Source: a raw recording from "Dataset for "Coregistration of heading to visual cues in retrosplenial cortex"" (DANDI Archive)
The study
Awake mice are head-fixed under a two-photon microscope in a round, air-floated chamber with visual cues on its wall. Calcium activity is imaged in posterior dysgranular retrosplenial cortex, in local excitatory neurons or incoming axons, to ask how this cortex relates the sense of heading to visual landmarks.

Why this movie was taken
One of many recordings comparing cell and axon populations under different cue and rotation conditions. Here a motor turns chamber wall and floor around male mouse SKKS094 (Slc17a7-Cre; AAV-Syn-GCaMP6s in the anterodorsal thalamic nucleus). The wall pattern (stars and bars) repeats every 180°. GCaMP6s in thalamic axons brightens when calcium rises; stray labelled cell bodies or dendrites may show. Left: fluorescence, fixed contrast. Right: dF/F against each pixel's 25th percentile, black -21.7% to white +215%. Clip 0-59.6 s of the first rotation block, 150 frames, 0.4 s apart (4 raw frames averaged; timed at 10 frames/s as in the paper, though the file states about 20). Heading starts at 239°; full turns end at 18.6, 36.9 and 55.4 s. Cue positions were not recorded. Pixels 1.82 µm. Sideways motion is corrected; focus shifts remain, and bleaching is uncorrected.

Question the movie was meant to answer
Does activity in these axons vary with heading relative to the chamber, and if so, how does it relate to the repeating cues across turns?

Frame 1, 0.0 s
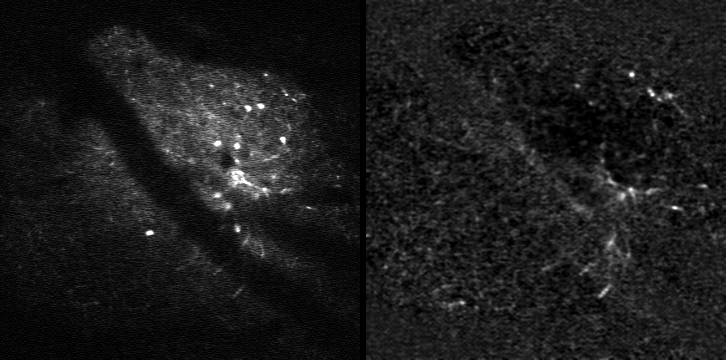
Anterodorsal thalamic neurons, many of them head-direction cells in other work, send axons into retrosplenial cortex, where heading can be combined with visual landmarks. Each cell fires most around one preferred heading, and its spikes let calcium into its boutons, so GCaMP6s brightens there, with a decay lasting roughly a second. The head-fixed mouse does not turn, so its inner ear should report no rotation. Any heading signal must rest largely on the moving chamber. Because the wall repeats every 180°, axons following the pattern alone should peak twice per turn, about every 9 s, while axons tracking a unique heading should peak once, about every 18.5 s.

The labelled axons form a dense, fine-grained wedge of neuropil beside an unlabelled band, probably a blood vessel's shadow. Compact bright spots and a branched cluster stand out; these may be swellings, thick axons or stray labelled cells.

At 239°, much of the wedge sits at or below its baseline in dF/F, so most of its axons are probably quiet. Calcium appears raised in the branched processes along the wedge's lower border and in a few thin strands beyond it, although a focus offset could produce the same contrast. One frame cannot show heading tuning.

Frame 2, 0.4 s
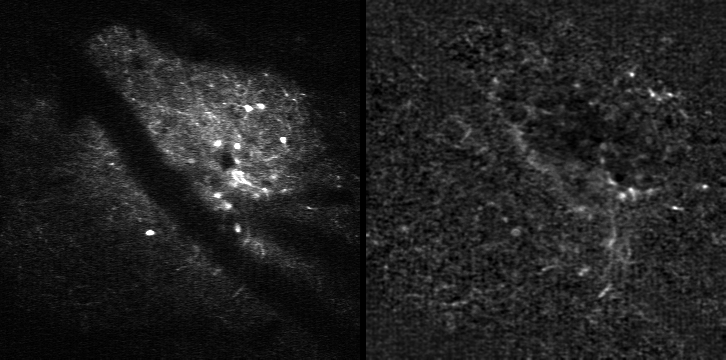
The chamber turns only about 8° here (18.6 s per turn), a small step compared with the tens of degrees over which head-direction cells typically fire in other work, yet the whole axon field brightens by about 15%. Calcium can rise that fast, but a gain shared by dim and bright neuropil alike, at the very start of the clip, could equally be tissue settling, so it cannot be assigned to heading. The core of the wedge is still below its baseline, though less so. The branched processes at its lower border and the beaded strands at its far edge stay raised, as GCaMP6s's slow decay would allow even if spiking had already stopped.

The clearest local gain is a faint strip where the axon field meets the unlabelled band. Axons there may be starting to fire, but a rise that follows the border so closely is more simply explained by a small focus shift or a change in the vessel's width.

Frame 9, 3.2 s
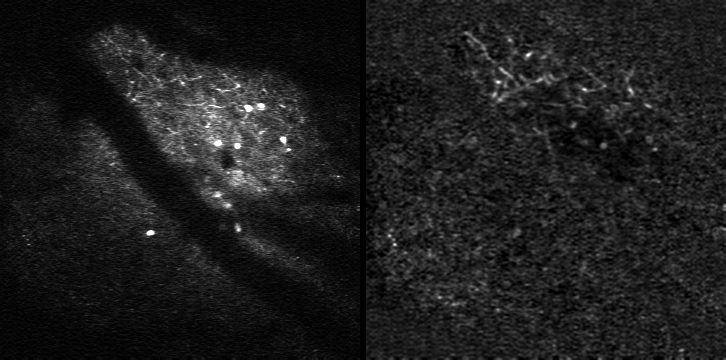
Different branched processes light up in turn as the chamber turns about 54°, probably as several labelled cells rise and fall in calcium. Those along the lower border fade over roughly 2 s, about as fast as GCaMP6s could decay after firing stops. Meanwhile, short branches and one long, thin process appear around a bright spot in the upper wedge, are clear from 1.6 to 2.8 s, then weaken as a branched network emerges near the narrow tip. By 3.2 s a short row of beads also comes up far across the unlabelled band, probably boutons along one axon.

The fixed texture of the neuropil changes little while this happens, so a large focus sweep is unlikely, although a small one could help decide which branches show. The radiating branches make the bright upper spot probably part of a stray labelled cell, so its calcium may not be thalamic input. Such a sequence could come from cells with successive preferred headings or from firing unrelated to heading. Return at the same heading next turn would support tuning.

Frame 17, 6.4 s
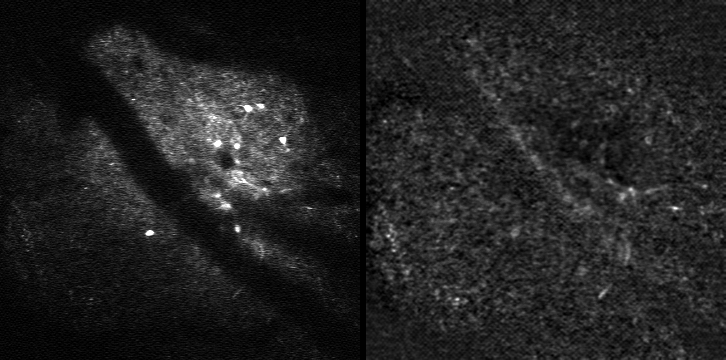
The branched processes on the wedge's lower border become active again after about 116° of rotation, too early for either simple heading hypothesis: pattern-following cells should repeat after 180°, and cells with one preferred heading after 360°. They emerge by 5.2 s, are strong by 5.6 to 6.0 s and retrace the opening outline closely, so the same processes have probably fired twice. The strip beside the unlabelled band follows by 6.4 s, restoring much of the opening arrangement.

Before this, the network near the narrow tip peaks at 3.6 s and fades over about 1.5 s, a rate that GCaMP6s decay allows. The row of beads far across the band stays raised throughout, which makes it a good candidate for sustained calcium in one thalamic axon. The neuropil's fixed texture holds steady, so focus need not explain these changes. An internal heading signal without inner-ear input might drift relative to the chamber, but arousal or movement could also drive such firing. The wedge's core stays below baseline, although the wedge as a whole begins to brighten slightly by 6.4 s.

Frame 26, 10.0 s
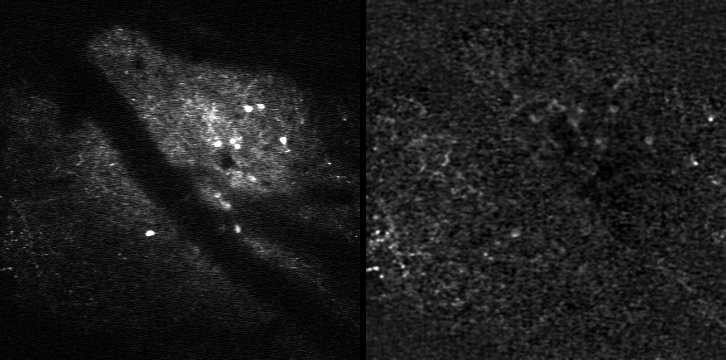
The axon population does not restore its opening pattern as rotation passes 180°, at about 9.3 s, and nothing yet supports simple twice-per-turn tuning. The lower-border branches, active at the start, fade after 6.4 s over about 1.5 s and are missing at 9.6 to 10.0 s.

Instead, short branches around the bright upper spot appear by 7.2 s, only partly overlapping those seen near 2 s, and fade after about 8.8 s as a network deeper in the wedge emerges. The wedge's diffuse signal, slightly raised since 6.4 s, falls by about 12% between 9.2 and 10.0 s.

The row of beads across the band stays raised to about 8 s and weakens by 10.0 s, an active spell of more than 100°. As it weakens, a denser cluster of beads nearby brightens over about 0.8 s, along with isolated spots beyond the wedge. The beads are probably axonal boutons. Because the neuropil's fixed texture is at its steadiest here, firing is a better explanation than a focus shift, though shared onsets could reflect arousal as well as heading.

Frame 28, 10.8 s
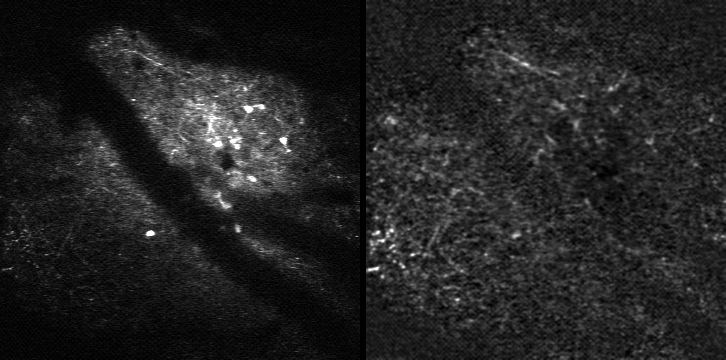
A long, thin process near the wedge's narrow tip lights up by 10.8 s, at about 209° of rotation, probably as calcium rises in one axon or dendrite. A spike invades such a process within milliseconds and GCaMP6s rises in a few tenths of a second. The wedge's diffuse neuropil brightens by about 16% between 10.0 and 10.8 s, partly recovering from its earlier dip, and short branches emerge deeper in it, so many labelled processes may be gaining calcium together. The fixed background texture changes only slightly, so a small focus change could contribute but need not be the cause.

Across the unlabelled band, one short strand gives way to others at 10.4 s, which then weaken. The isolated spots beyond the wedge weaken by 10.8 s. The cluster of beaded boutons far across the band stays raised throughout, as sustained calcium would do.

On the repeating pattern, this heading matches about 1.5 s, when another long process was visible, but that one ran from the bright upper spot and is a different structure. Nothing here supports 180° tuning.

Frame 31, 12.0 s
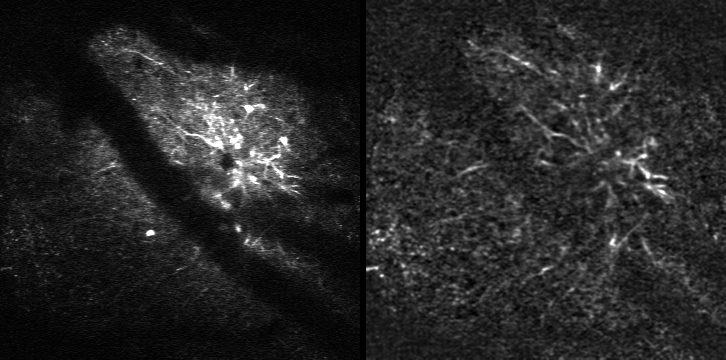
The axon field brightens as a whole while branched processes light up one region after another over 23° of rotation. Diffuse signal in the wedge reaches about 29% above its 10.0 s level, about 14% above its level before the dip then, and the gain includes the tip, core and far side. This could be shared calcium in many thalamic axons, perhaps with arousal or movement, although out-of-focus light from the bright branches probably adds to it.

The tip's long process peaks at 11.2 s, branches at the lower border emerge at 11.6 s, and by 12.0 s a long forked process and finer strands surround the dark round gap, with others beyond the band. Most take 0.4 to 0.8 s to rise, as GCaMP6s does. Their thickness and radiating arrangement suggest dendrites of stray labelled cells, though continuity with a cell body is not visible.

The beaded boutons across the band begin to fade by 12.0 s after about 2 s of raised signal. These lower branches follow a different outline from those at 0 and 6.0 s, so they are other processes and give no 6 s recurrence.

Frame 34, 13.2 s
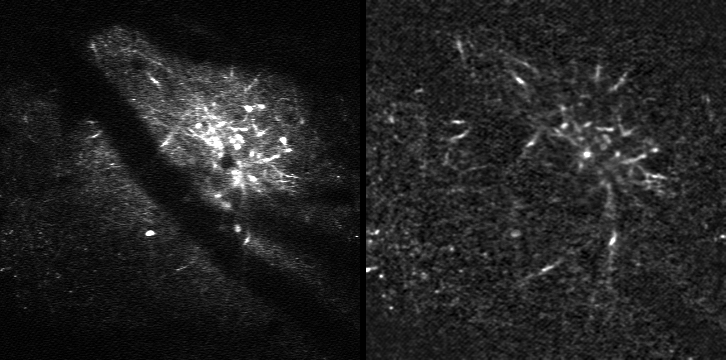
The branched processes deeper in the wedge are losing calcium, each at a pace GCaMP6s allows. The long forked process peaks at 12.0 to 12.4 s and then declines smoothly over about 2 s, breaking into segments as its dimmer parts sink into the background. The tip's long process likewise fades as a neighbouring short segment emerges. Short segments and compact spots newly visible at 12.8 to 13.2 s are probably other processes, perhaps cut across by the plane.

The lower-border branches also weaken gradually. From 12.4 s, a process extends from near the dark gap toward and past the unlabelled band. This radial layout supports dendrites of stray labelled cells, although no cell body is resolved.

The wedge's diffuse signal falls by only about 6% and stays well above its 10.0 s level. A rise this broad and lasting is not the brief volley expected of axons sharing one heading. A few spots across the band, probably boutons, remain raised.

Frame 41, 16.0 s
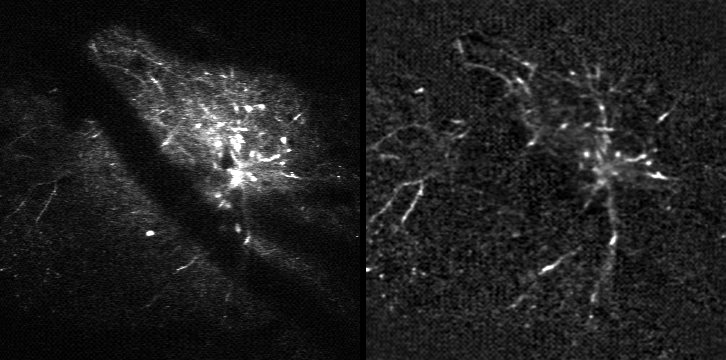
A branched cell near the dark gap becomes strongly active over this 54° of rotation. A long process near the wedge's narrow tip brightens again at 14.0 to 14.4 s along the path it took at 11.2 s, as a second calcium rise would do, while the process crossing the unlabelled band dims. From about 14.8 s the reverse happens: that process strengthens, and by 16.0 s it joins a bright hub beside the dark gap, with other branches radiating from it. This convergence supports a stray labelled neuron, with the hub either its cell body or a branching dendrite trunk.

Forked processes far across the band become visible from 15.2 s, so other labelled cells may share its drive, perhaps through arousal. The fixed neuropil texture shows no large change, which makes calcium a better explanation than a new focal plane. The wedge's diffuse signal drifts down slightly but remains raised, so no fresh axon-wide burst occurs.

The lower branches here have different outlines from those near 6.4 s, about 186° earlier, so that spacing is not evidence of 180° tuning. They partly overlap those near 12 s.

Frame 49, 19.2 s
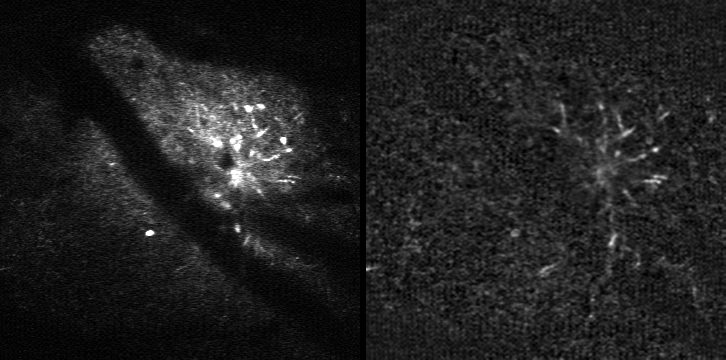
The branched cell, probably a stray labelled neuron, gradually loses signal as the chamber completes its first full turn at 18.6 s, and the thalamic axons show no wedge-wide response to the returning heading. Its hub and the process crossing the unlabelled band stay strong to about 18.0 s, then weaken together. That slow, shared decline, along preserved outlines, is what falling calcium looks like as firing wanes.

Other cells follow their own course: the tip network and forked processes across the band fade mostly between 16.4 and 18.0 s, while short branches emerge above the hub by 17.2 s and remain at 19.2 s. The wedge's diffuse signal stays nearly level.

At 19.2 s the heading nearly matches that at 0.4 s. Lower branches are visible, but they are those of the 16 s cell, with outlines unlike the opening set, and most thin strands beyond the wedge are faint. The field as a whole shows no likeness to the opening, so this first comparison gives no support to once-per-turn tuning.

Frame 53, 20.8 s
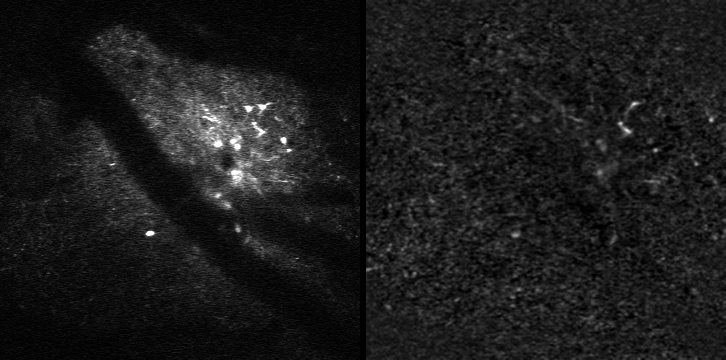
The branched cell beside the dark gap keeps losing calcium over 31° of rotation, while one kinked process in the upper wedge strengthens. The cell's radiating branches and the process crossing the unlabelled band weaken steadily, leaving a faint hub by 20.8 s. This decline, under way since about 18 s, suits waning activity. The wedge's diffuse signal falls with it by about 13%, so the thalamic axons show no shared rise, and some of that light may have come from the fading cell.

The upper process changes shape as it brightens: a short fork at 19.2 s becomes a longer, bent strand by 20.8 s. Calcium in one branch should light the same outline more strongly, so either a further branch has joined in or a small part has entered focus. A tip strand and far-edge spots come and go around 19.6 to 20.4 s, consistent with brief local firing.

The lower branches fading here are not those that faded near this heading in the first turn, so the similar order of events is no evidence for once-per-turn tuning.

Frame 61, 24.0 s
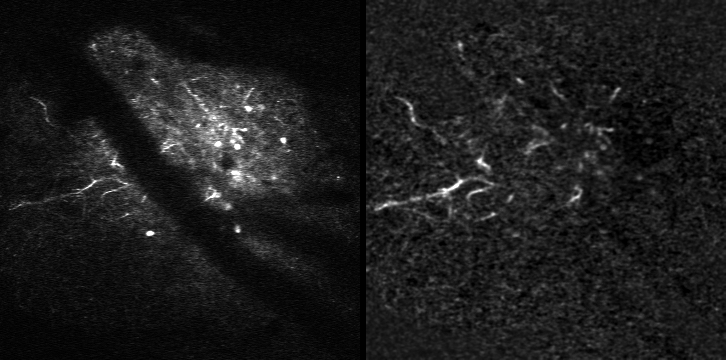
A branched arbor beyond the unlabelled band becomes active during 62° of rotation. It is nearly absent at 20.8 s, faint at 21.2 s and strong by 21.6 s, and its main trunk still holds at 24.0 s. So rapid an onset along connected branches, held for about 2.5 s, is probably a sustained calcium rise. More than one cell may be involved: the lower fork rises with the trunk but weakens from 22.4 s, while a short branched segment beside the band strengthens and stays. The wedge's far side falls below baseline as fine processes emerge deeper in it. The smooth, forked trunk could be a stray dendrite or a thick axon.

My notes report no such arbor at the matching headings of the first turn, about 2.7 to 5.5 s, which argues against once-per-turn tuning. Processes here were strong near 16 s, about 120° earlier, but followed different outlines, so 180° tuning gains no support either. The row of beads active across the band at these headings in the first turn also stays dark. The thalamic axons show no wedge-wide rise.

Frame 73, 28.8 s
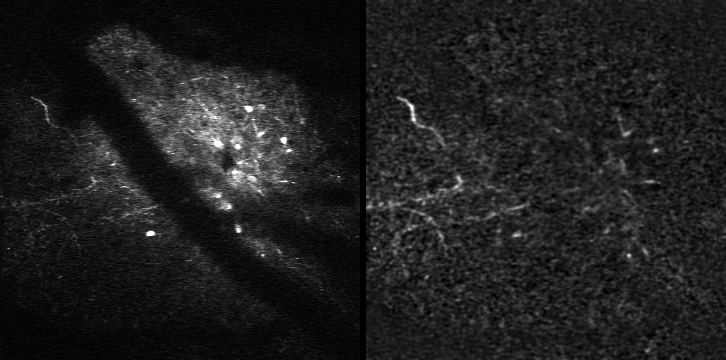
The arbor beyond the unlabelled band briefly reveals more of its branches, then loses calcium. At 24.8 s many short twigs surround the trunk and a small process at the wedge's lower border is also strong; neighbouring twigs may have joined the activity, or a slight focus change may have revealed them. From 25.2 to 27.6 s trunk and twigs fade together, largely keeping their outlines, as falling calcium in one cell or axon would produce.

As rotation passes 180° of the second turn, near 27.8 s, different processes appear: a straight thin strand reaching the band, a curved branch farther out and short segments inside the wedge. The neuropil's fixed texture is steady, so these are more probably other cells becoming active than a new focal plane. The kinked process at the field's far edge dims with the arbor but recovers alone by 28.0 s along a similar path, as renewed calcium would.

Strands across the band also appeared near this heading in the first turn, about 10 s, but their outlines do not match these. The beaded boutons active then stay dark now. The wedge's axons still show no shared rise.

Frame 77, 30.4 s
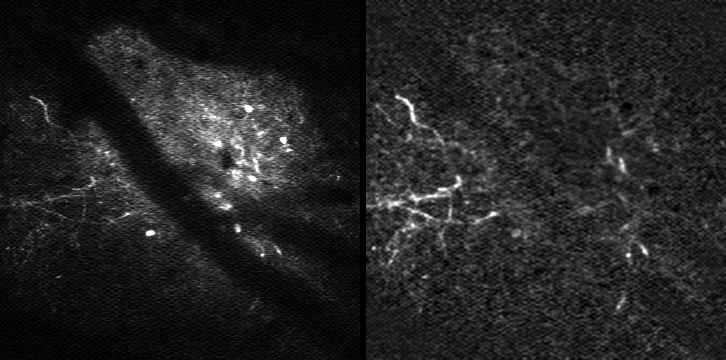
The arbor beyond the unlabelled band is active again, through a second calcium rise, while the thalamic wedge brightens only slightly over 31° of rotation. Its trunk, lower fork and descending branch strengthen together by 29.2 s, retracing their outlines of about 22 s, stay strong to about 30.0 s, then begin to weaken. That sequence fits GCaMP6s, which rises in a few tenths of a second and decays over a second or more.

Short segments beside the dark gap and at the wedge's lower border brighten in the same step, so separate cells may share a drive such as arousal. The straight strand near the band shortens and loses its far end, and by 30.0 s a short branch linking trunk and fork appears after the trunk is already strong, so small local differences remain. The kinked far-edge process keeps its outline throughout, as sustained calcium would.

This return comes roughly 145° after the arbor's onset near 22 s, a poor match to both 180° and 360° tuning.

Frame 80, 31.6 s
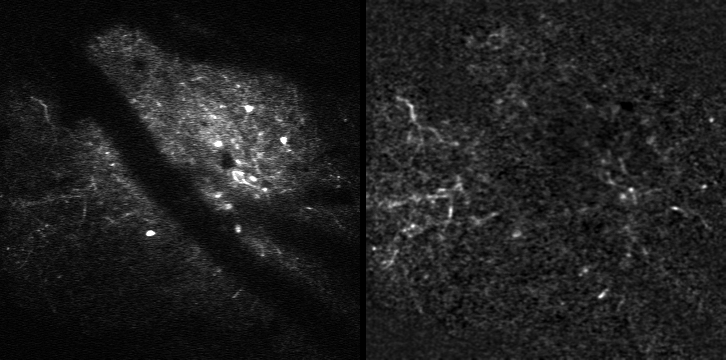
The arbor beyond the unlabelled band loses signal over 24° of rotation, probably through falling calcium in one cell or axon. Its trunk and lower fork dim steadily from 30.4 to 31.2 s while largely keeping their outlines, at a rate GCaMP6s decay allows. The kinked far-edge process dims more slowly, also along its own path. The arbor's short linking branch remains bright at 31.6 s as the trunk weakens, and an oblique process in the upper wedge appears only briefly.

Meanwhile the lower-border branches below the dark gap that were active at the opening and near 6 s start to return, faint at 31.2 s and clear by 31.6 s along the same outline, with a thin strand past the wedge. Their heading now differs by about 105° from the opening and by nearly 150° from the second event. Three activations at three unrelated headings argue strongly against heading tuning for these processes, and the branches that faded near this heading in the first turn were different ones. The thalamic wedge still shows no shared rise.

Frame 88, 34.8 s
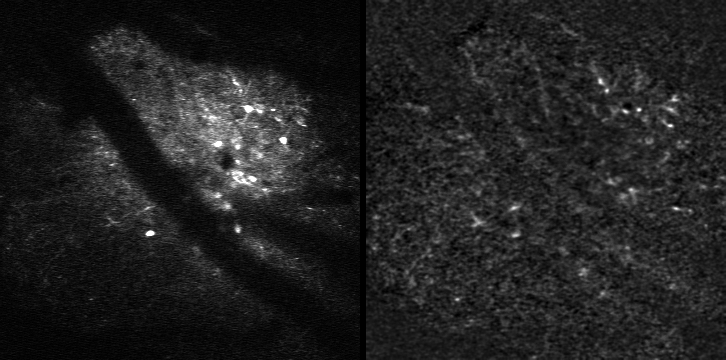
Several branches beyond the unlabelled band become active and fall silent over about 63° of rotation, probably dendrites of stray labelled cells. By 32.8 s several of them converge at the band's edge, replacing the earlier trunk and fork, while two thin, nearly parallel processes appear inside the wedge. This fan suggests one cell's dendritic tuft, although a branching axon remains possible. All weaken together from 33.6 to 34.4 s. The lower-border branches of the opening are also strong at 32.4 to 33.2 s.

A small star-shaped structure nearby, perhaps a cell body or branch point, brightens at 32.0 s, peaks near 32.8 s and fades more slowly, so falling calcium is plausible there. From 34.4 to 34.8 s short segments and puncta light up around the bright upper spot. The fixed neuropil texture holds while they do, so calcium rising in a cell there is a better explanation than a focus jump.

In the first turn, the hub and far branches were strengthening near the heading of 34.4 s; now the far branches fade and no such hub returns, against once-per-turn tuning. The thalamic wedge still shows little shared rise.

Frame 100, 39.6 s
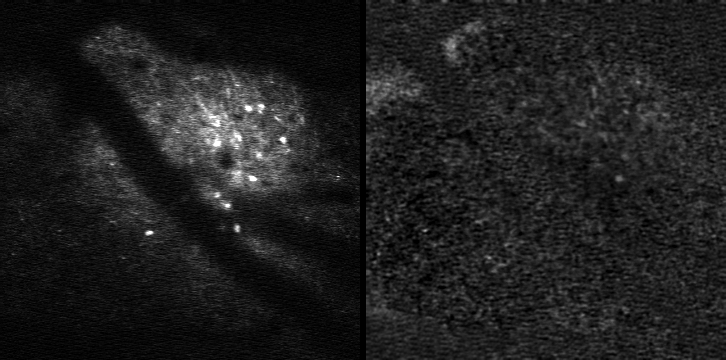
A branched neuron in the upper wedge, probably a stray labelled cell, shows raised calcium along connected processes as the second turn ends at 36.9 s, then loses signal. By 35.6 s the segments of 34.8 s join a long process leaving the wedge, with tufts around the bright upper spot and at the far edge. They hold for about a second and decline over about 2 s. By 37.2 s finer branches are active deeper in the wedge. The star-shaped structure vanishes by 36.4 s, returns at 38.0 s, then fades, about 100° after its previous peak. The wedge's diffuse signal rises by about 12% from 36.4 to 38.4 s and falls again, a modest shared gain that scattered light could partly explain.

At 39.6 s the imaged tissue itself changes. Almost all branches are gone, the neuropil's fixed texture, steady for the whole clip so far, loses much of its match, and diffuse patches border the wedge's tip and lie across the band, so the brain has probably shifted in depth.

Branches near this upper spot at about 1.6 to 2.8 s in the first turn belonged to a different set, so there is no once-per-turn match.

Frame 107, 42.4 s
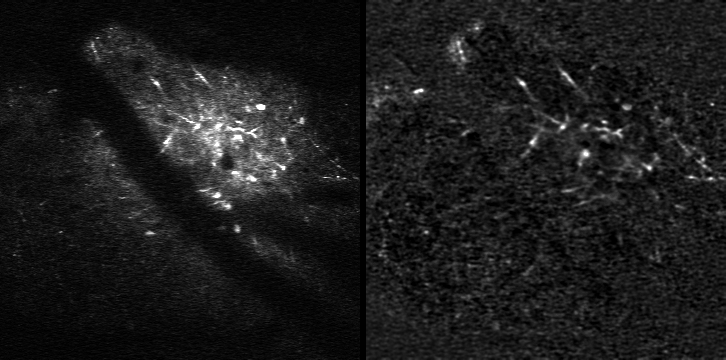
The mouse's brain now sits at a different depth, and new labelled processes become active in that plane during 54° of rotation. By 40.0 s the neuropil is nearly featureless, and the compact bright spot across the band, steady until then, has dimmed sharply; there is no comparable sideways movement. The background texture does not return to its former pattern by 42.4 s, so what is seen here cannot be compared simply with earlier turns.

Within the new plane a forked process at the lower border emerges by 40.4 s, beaded strands at the far edge by 40.8 s, and branches around a compact hub beside the dark gap by 42.0 s. Settling tissue probably reveals some of them. Calcium may still contribute: the beaded strands, probably axonal boutons, keep their layout while dimming after 41.6 s.

The lower fork follows another outline than the branches at 0 and 6.0 s, so it is not a recurrence of them, and the arbor beyond the band that dominated these headings in the second turn is absent. The thalamic wedge still shows no clear shared rise.

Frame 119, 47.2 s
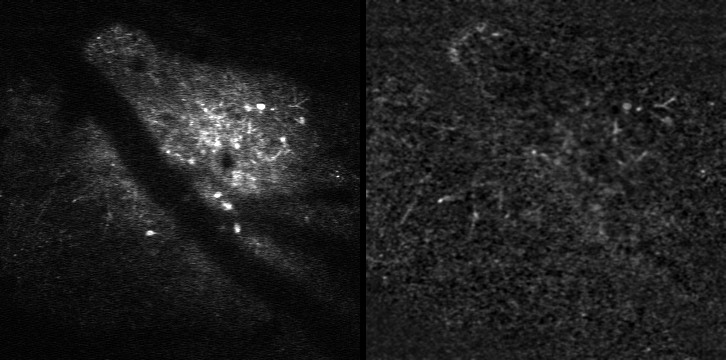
The branched processes in the middle of the wedge probably lose calcium over this 93° of rotation, while the thalamic axons give no clear shared burst. Processes converging on a bright node stay strong to about 43.6 s, then dim over about 2 s while largely keeping their outlines, as GCaMP6s decay would produce. Their layout suggests dendrites of a stray labelled neuron. The segment across the unlabelled band and the far-edge beads also fade, and the neuropil softens by 46.4 s, so focus may contribute.

By 47.2 s a small forked process appears at the wedge's upper far edge, resembling part of the upper neuron seen at 35.6 s, along with short segments inside the wedge and thin strands across the band. The compact spot across the band regains its brightness, so the tissue is probably drifting partly back in depth and refocusing adds to these arrivals. Strands across the band also appeared just past 180° in both earlier turns, but their outlines differ each time; these look more like the forks of about 16 s, at a heading some 120° away. They therefore give no once-per-turn recurrence. The wedge's core now lies near baseline, with a faint diffuse rise.

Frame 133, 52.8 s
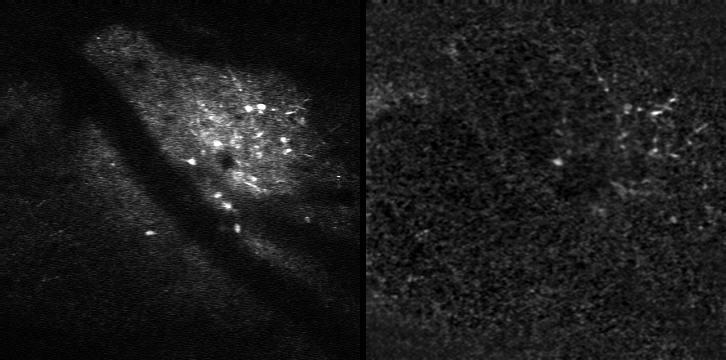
Labelled processes appear on opposite sides of the unlabelled band in succession over about 108° of rotation, through some mixture of firing and drifting tissue. Across the band, a long process and its forks are clear at 48.0 s, weaken by 49.2 s and are nearly gone by 50.0 s, a fade that falling calcium could produce. A branch at the wedge's edge meanwhile shrinks to a compact spot that persists to 52.8 s; the plane has probably moved from along this process to across it, although raised calcium may help sustain the spot.

Far-side segments then strengthen by 50.8 s. A forked lower-border process appears at 51.2 s and dims by 52.8 s. Its outline resembles the branches of the opening and of 6 s, at an unrelated heading. The background texture dips as it appears, so focus probably contributes.

The heading of 48.0 s matches that of 29.5 s in the second turn, when an arbor was strong across the band, but the outlines differ, so this is not the arbor returning. The first turn's hub and band-crossing process do not return near 52 s. The wedge's faint diffuse rise subsides by 50.8 s.

